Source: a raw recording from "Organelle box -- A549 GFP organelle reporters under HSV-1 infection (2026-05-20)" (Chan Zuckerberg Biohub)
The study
Live A549 human lung adenocarcinoma cells, each well carrying one GFP-tagged organelle marker, are left uninfected or given mCherry-tagged herpes simplex virus 1 (HSV-1) at MOI 3 and imaged on a spinning-disk confocal.

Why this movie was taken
It is one of 15 fields of the infected LAMP1 well (B3); 9 fields of an uninfected well (A3) are the control. The collection records organelle markers, cell structure, nuclei and viral signal together over time; this field was not chosen for what it shows. Four panels show one field: top left, GFP-tagged LAMP1 (lysosome marker), a maximum projection that may not span the cells' whole depth; top right, label-free phase reconstructed from brightfield, one plane; bottom left, the virus's mCherry, which fills infected cells, one plane; bottom right, Hoechst (DNA), one plane. There are 8 frames, at 0, 3, 6, 9, 12, 15, 18 and 21 h after virus was added; 0.349 µm per pixel. Fluorescence is reduced in size, with gamma 0.7 and fixed contrast; the brightest parts can saturate. Bleaching, drift and focus are uncorrected. Cells can move, divide or detach unseen between frames. Fields of one well may overlap and are not independent replicates.

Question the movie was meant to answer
Do the LAMP1 signal, cell shape, nuclei and viral mCherry change over 21 h after virus is added, and if so when and in which cells?

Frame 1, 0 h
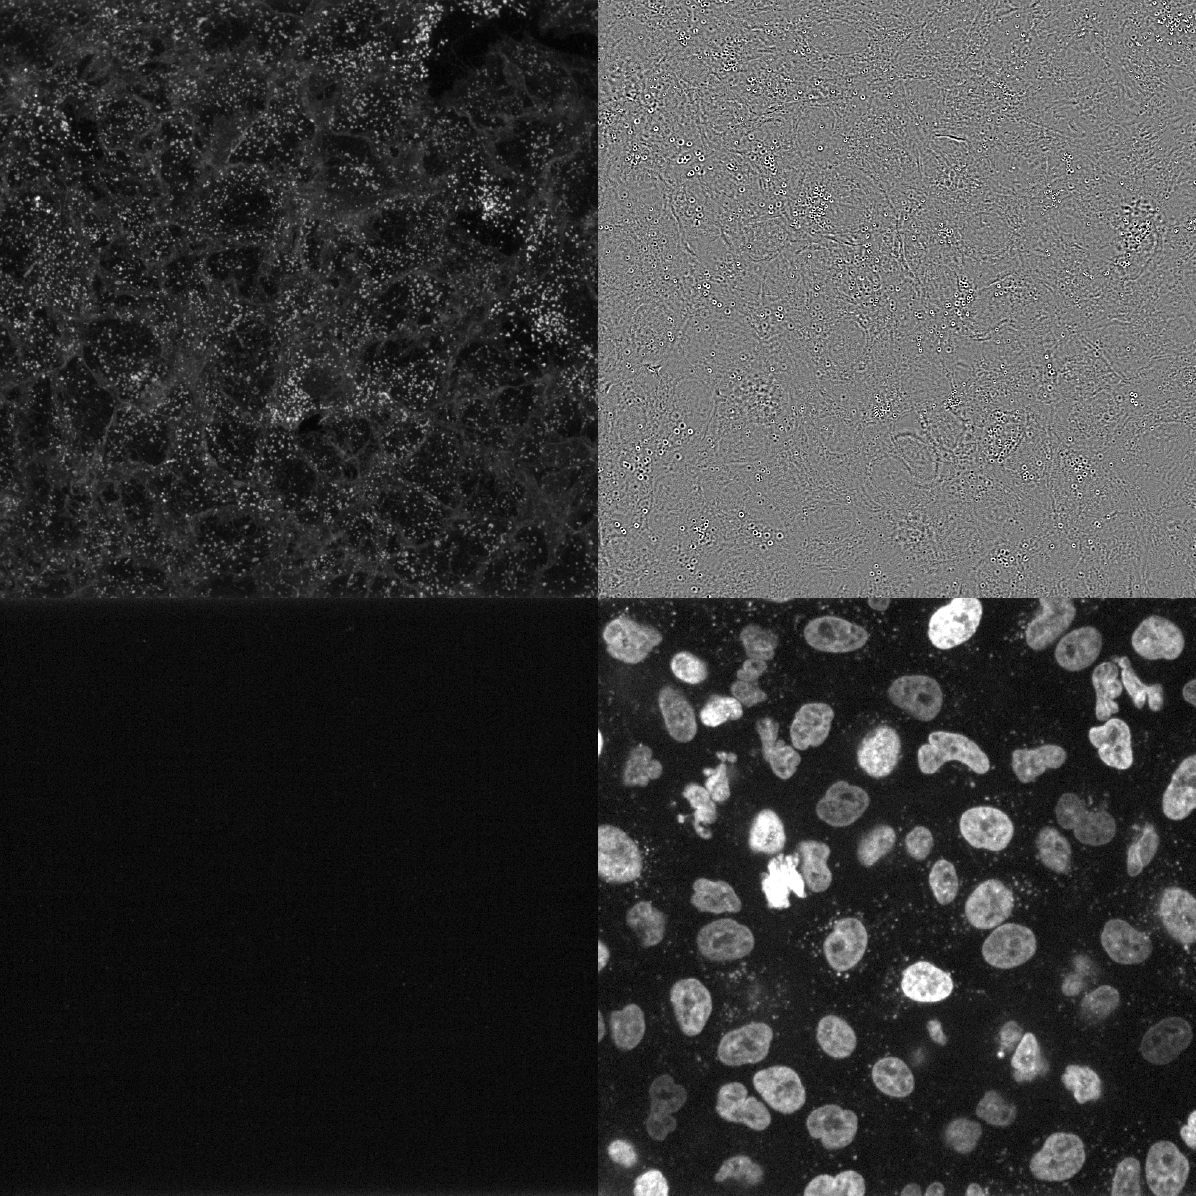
These A549 cells form a nearly confluent epithelial sheet whose lysosomes are made visible by LAMP1, a heavily glycosylated protein of the lysosomal membrane. Lysosomes receive endocytosed and autophagic cargo, degrade it, and move along microtubules between the cell centre and the periphery. HSV-1 enters by membrane fusion at the surface or after endocytosis, sends its capsids along microtubules to the nucleus, and there transcribes and copies its DNA. New capsids leave the nucleus and acquire their envelope on cytoplasmic membranes, so infection may disturb both nuclear organization and endolysosomal traffic. At MOI 3, random delivery would leave about 5% of cells without an infectious particle.

At 0 h the cells show no detectable viral expression: mCherry is at background, as expected before viral genes have been expressed, though this cannot show whether virions have bound. LAMP1 marks many separate puncta spread through the cytoplasm around dark nuclear areas, with a few denser clusters, and a faint haze and cell outlines that probably reflect LAMP1 at the plasma membrane. Most nuclei are oval with textured chromatin and dark nucleoli, but several are already lobed or fragmented, and one very bright, ragged chromatin mass could be mitotic or dying. Those irregular nuclei therefore predate any viral effect.

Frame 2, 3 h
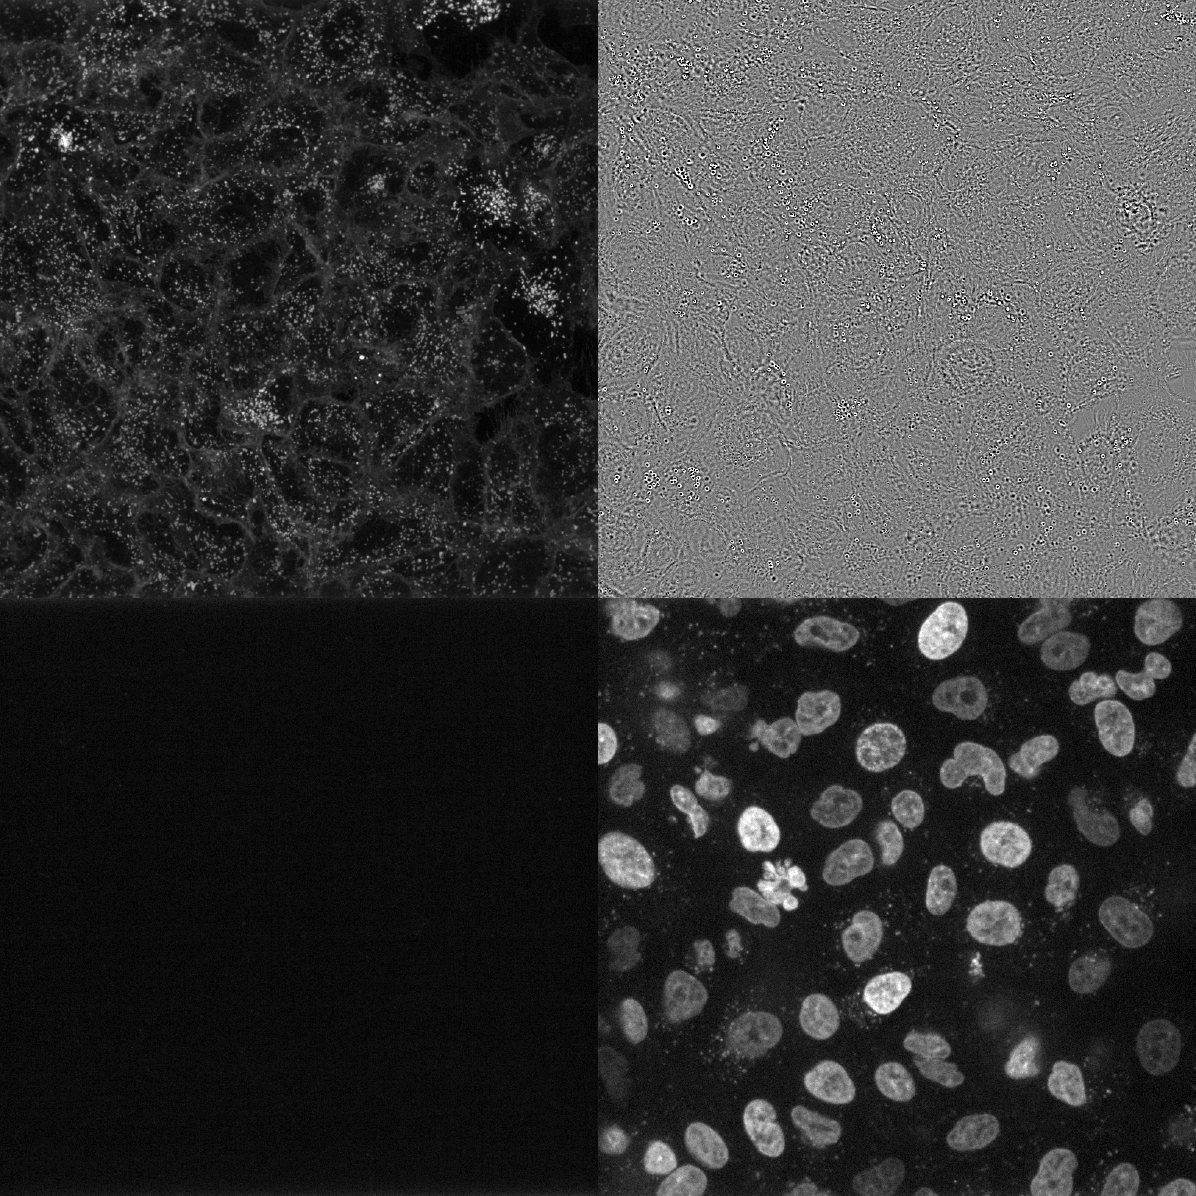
These cells still show no detectable viral expression 3 h after virus was added, with mCherry at background throughout. In other HSV-1 infections, entry and immediate-early transcription occur within these hours, so the virus may be active in nuclei before enough fluorescent protein has accumulated to be seen.

The lysosomes keep their dispersed arrangement: LAMP1 puncta fill most cytoplasm, and the few dense clusters, some already present at 0 h, do not mark a sheet-wide collapse toward nuclei. LAMP1 outlines of cell borders look sharper, but focus could account for that.

Most nuclei remain oval with visible nucleoli and no marginated chromatin. The ragged chromatin mass has opened into a less bright rosette of rounded lobes, which would fit failed mitosis with multilobed nuclear re-formation, or apoptotic fragmentation; ordinary mitosis would probably have finished. Nearby, one round nucleus has coarser, speckled chromatin, possibly early mitotic condensation. Neither can be assigned to the virus, and nuclei on the left that dimmed have probably left the focal plane.

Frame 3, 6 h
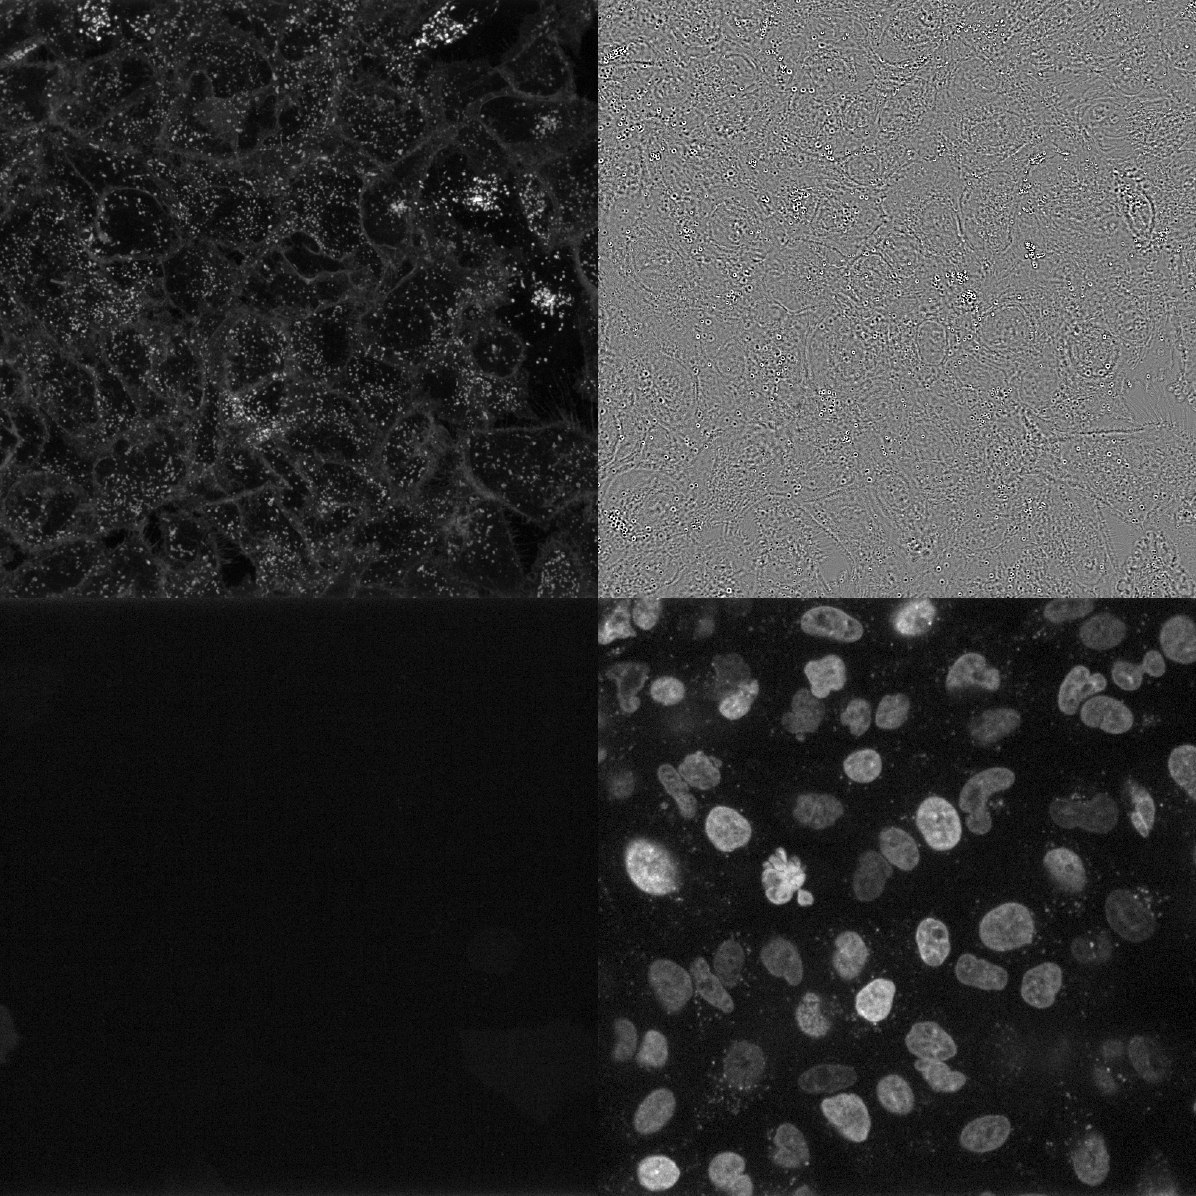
A few cells have now begun to accumulate viral mCherry, the first detectable viral expression: a faint, broad cell near the lower right, a rounder one above it, a brighter one at the left edge, and barely visible ones near the upper left and the bottom edge. Most of the sheet remains at background. Uneven onset is expected when cells receive different numbers of genomes and start transcription at different times (in other cells given one HSV-1 inoculum, reporter onset varied by more than 3 h [PMC5671993]), so dark cells may be infected but still below detection.

Lysosomes have not reorganized across the sheet. LAMP1 puncta stay dispersed, and dense clusters persist in cells without clear mCherry. The broad positive cell has relatively sparse puncta, but one thinly spread cell cannot establish a viral effect.

Nuclei under the two right-hand mCherry areas look dim, which could reflect focus as much as chromatin change. The rosette nucleus has persisted with fuller, petal-like lobes, favouring multilobed re-formation after failed mitosis over apoptotic fragmentation, without excluding slow death. It shows no detectable mCherry.

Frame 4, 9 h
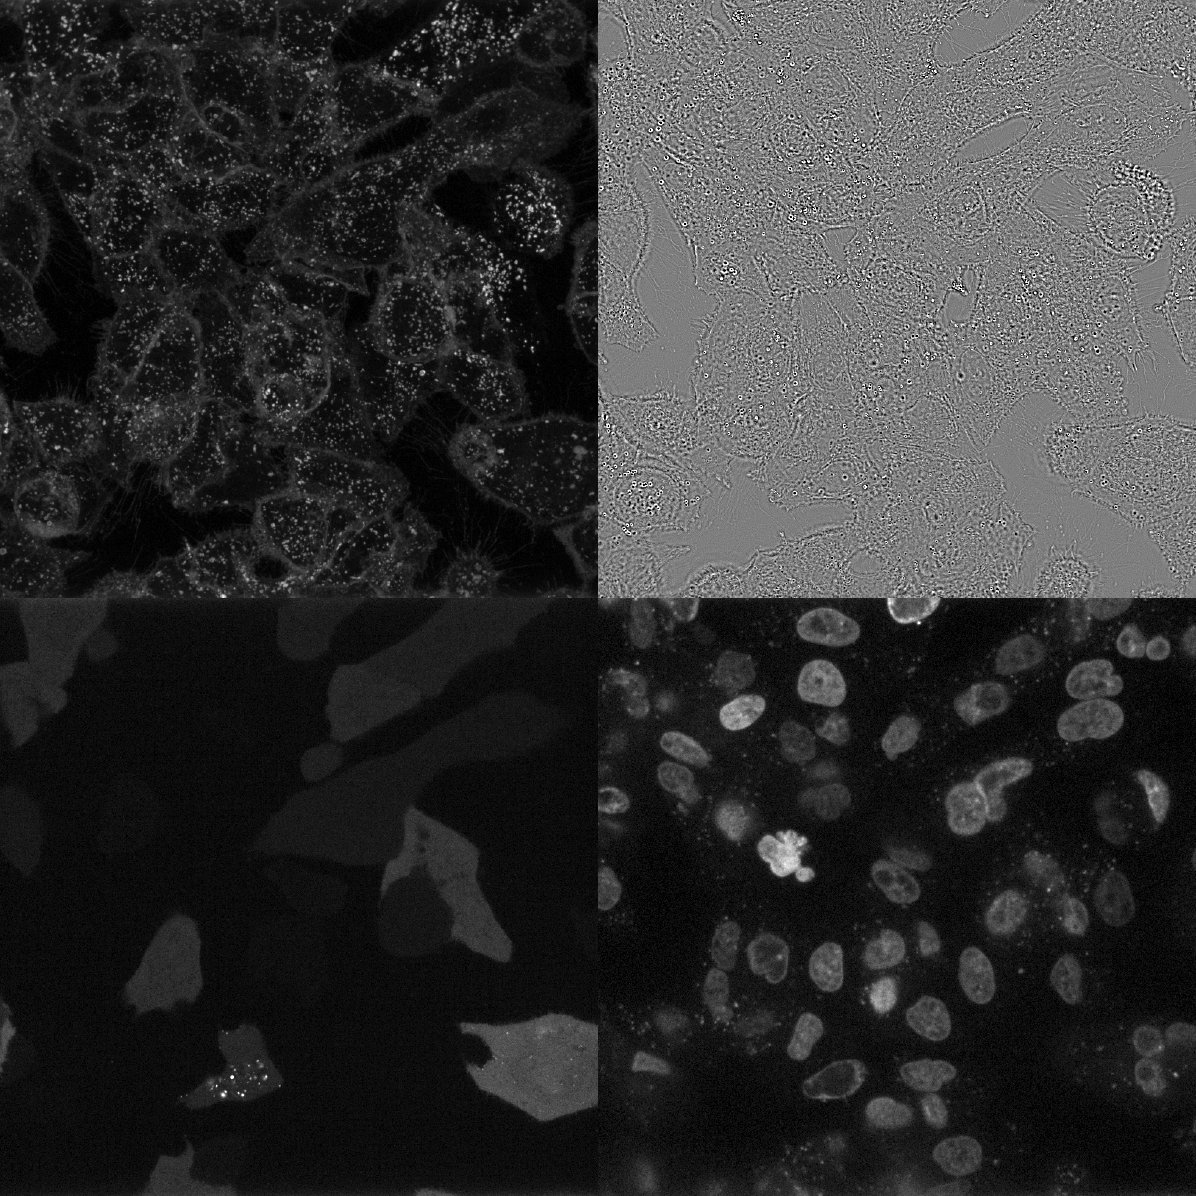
Viral gene expression has spread unevenly through the sheet between 6 and 9 h. mCherry now fills about twenty cells, roughly a third of the cell area, strongest and about equal in the broad lower-right cell and the left-edge cell that were already positive at 6 h; the rest remain dark. One positive cell holds bright mCherry puncta, perhaps aggregates or protein taken into vesicles.

Its nucleus, that of a positive cell just above it and a bright one at the top edge now have a chromatin rim around a dim interior. In HSV-1 infection, expanding viral replication compartments displace host chromatin to the nuclear edge [PMC6832731], so these cells are probably copying viral DNA; most mCherry-dark nuclei keep their texture.

The cells have also pulled apart, cutting their cover of the field from about 95% to 80% and leaving gaps crossed by thin retraction fibres. mCherry-dark cells border gaps too, and one dark cell has rounded up, but two uninfected fields held or gained cover over the same hours, so infection, some of it still undetected, is the likelier cause than general culture stress.

Lysosomes remain mostly dispersed in positive and dark cells, with no common clustering; LAMP1 packed into the rounded cell may simply reflect its shape. The rosette nucleus persists without mCherry.

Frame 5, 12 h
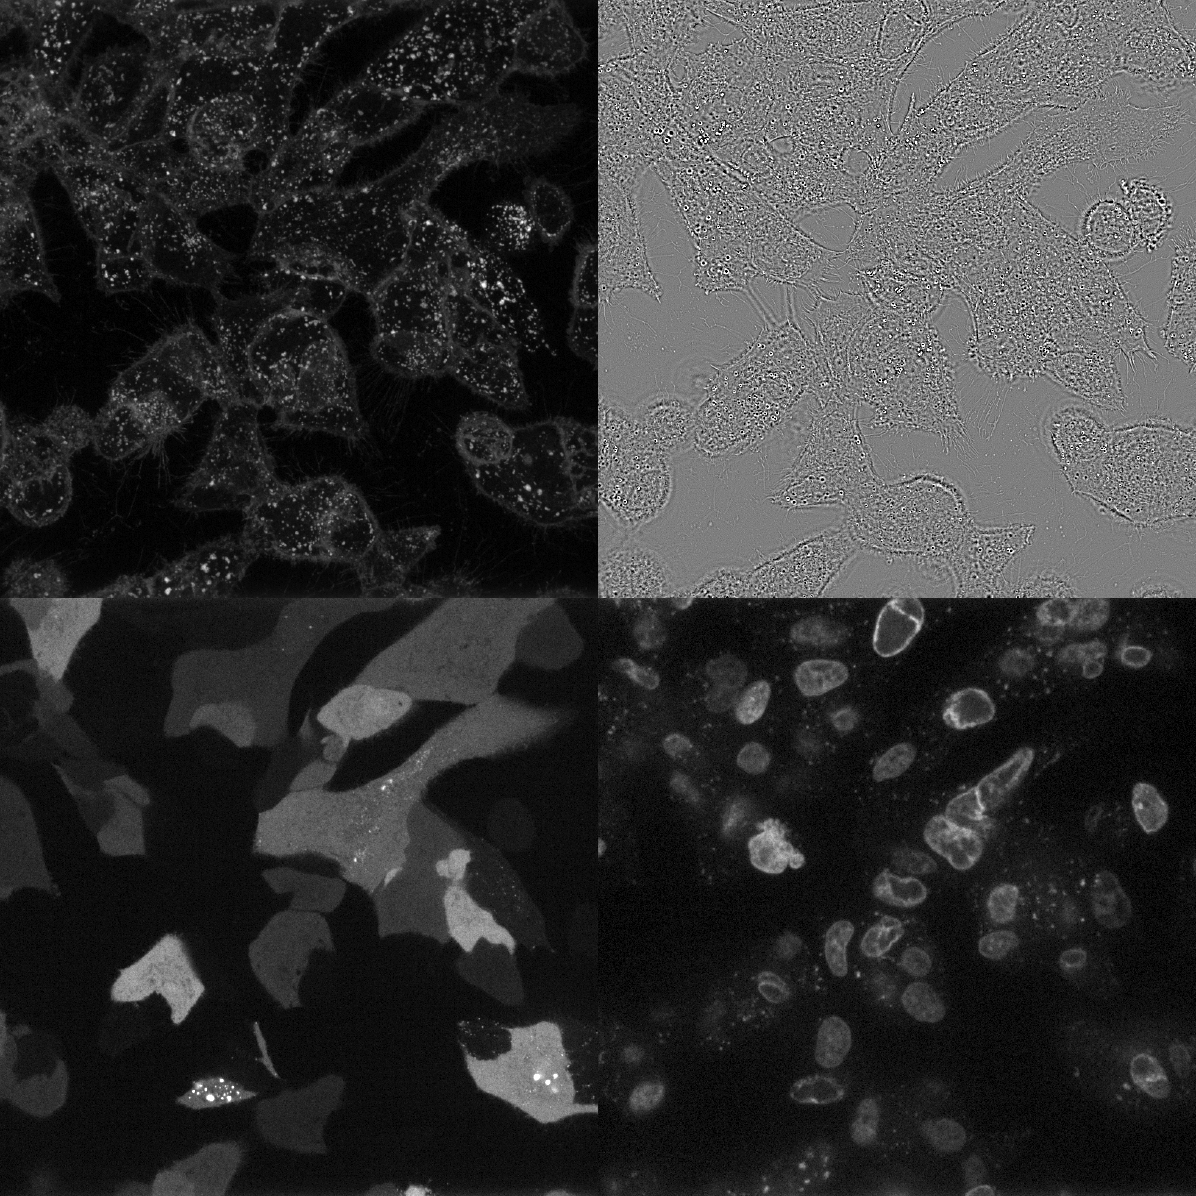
Viral expression has accelerated and spread: between 9 and 12 h mCherry rises in cells that were faint, notably the elongated central one, and appears in many that were dark. About two-thirds of the cell area is now positive but at very different levels, which could reflect staggered onset after the first inoculum, though early secondary spread is possible.

Chromatin margination has spread with it. The bright oval cell and the elongated central cell now have nuclei with a chromatin rim around a dim interior, suggesting viral replication compartments are filling more nuclei. The central cell's rimmed nucleus is lobed, but a horseshoe-shaped nucleus probably belonging to this cell was already there at 0 h, so the lobing need not be viral. A few rimmed nuclei lie where mCherry is weak or absent, so the reporter may lag behind infection.

Cells are retracting further, widening the gaps and narrowing contacts to strands. Lysosomes remain mostly scattered, but a positive cell at the bottom edge, the broad lower-right cell and a weakly positive cell on the right hold enlarged LAMP1 bodies, perhaps swollen or fused endolysosomes. The lower-right cell also has large mCherry foci over its nucleus, whether inside or beside it unclear. The rosette nucleus is more compact, still without mCherry.

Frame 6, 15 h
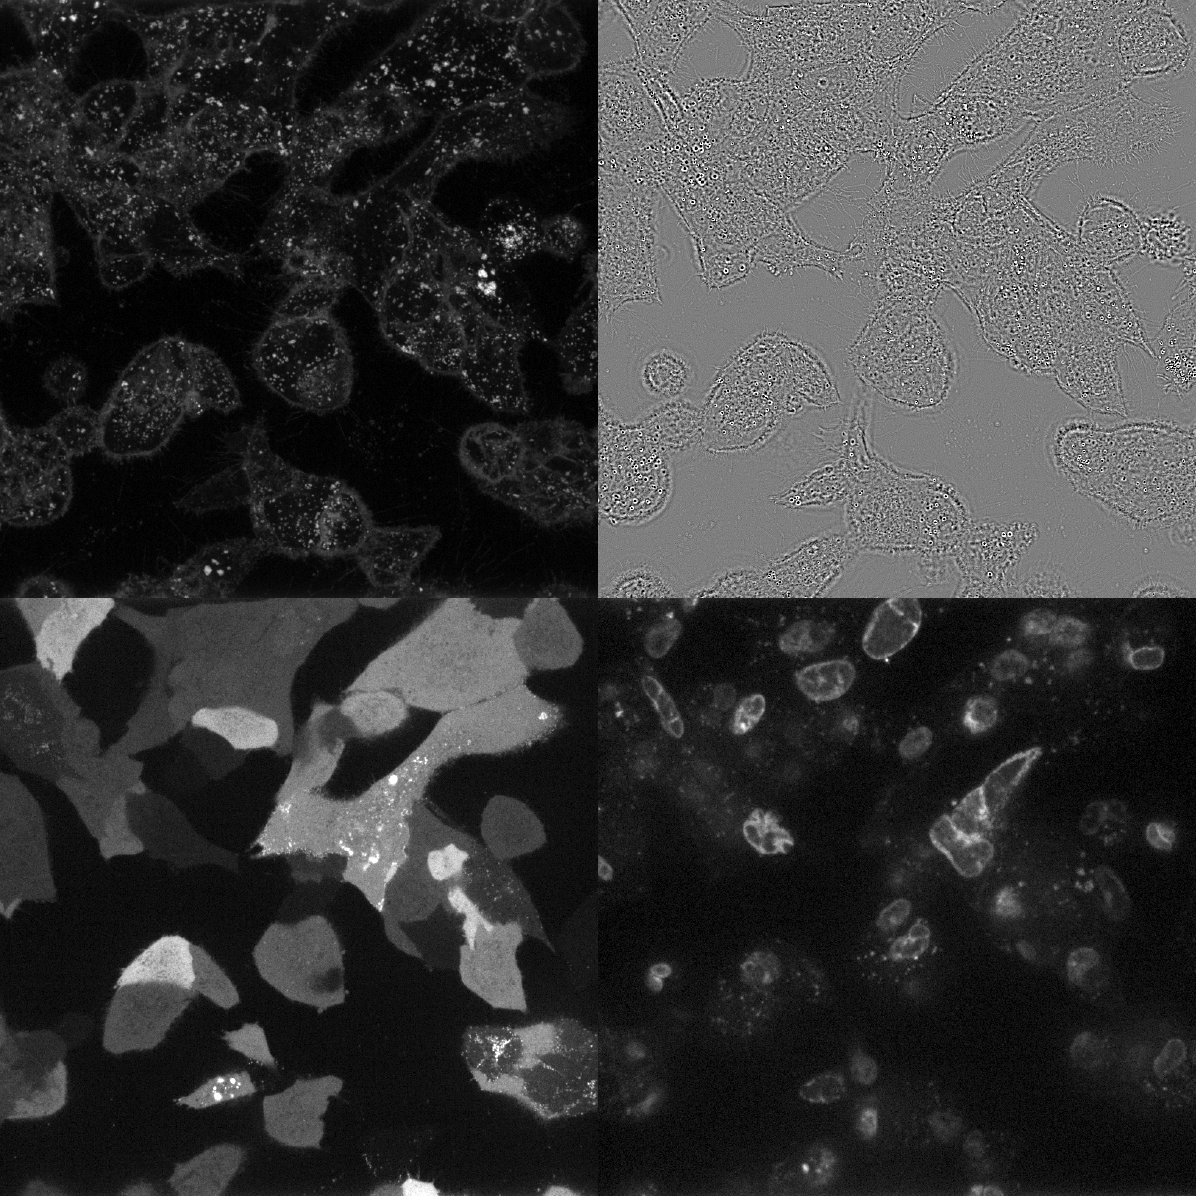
Infection is deepening, with viral protein now gathering into discrete foci as well as filling more cells. The elongated central cell, sparsely dotted at 12 h, holds many mCherry puncta and larger bodies, which could be protein aggregates, vesicular material or viral assembly sites. These foci do not coincide with LAMP1, so lysosomal uptake is not the simplest explanation there.

Previously dim or dark cells have brightened, including neighbours of strong expressers. Delayed first infection or spread of new virus would both fit. Even the cell with the rosette nucleus is now weakly positive, and its chromatin is broken into rims and strands, so it was probably infected late. Other in-focus nuclei also show rims around dim interiors.

Several cells have rounded and lost contacts, consistent with advancing cytopathic effect. LAMP1 puncta stay mostly dispersed, but in the weakly positive cell on the right the enlarged bodies that were spread out at 12 h have drawn together into one tight cluster. At the lower right, the broad cell's enlarged bodies are no longer evident and its bright area is broken up by dimmer, dotted areas, perhaps through retraction or overlap; the round cell against it, mostly dark at 12 h, now holds a mesh of bright mCherry foci.

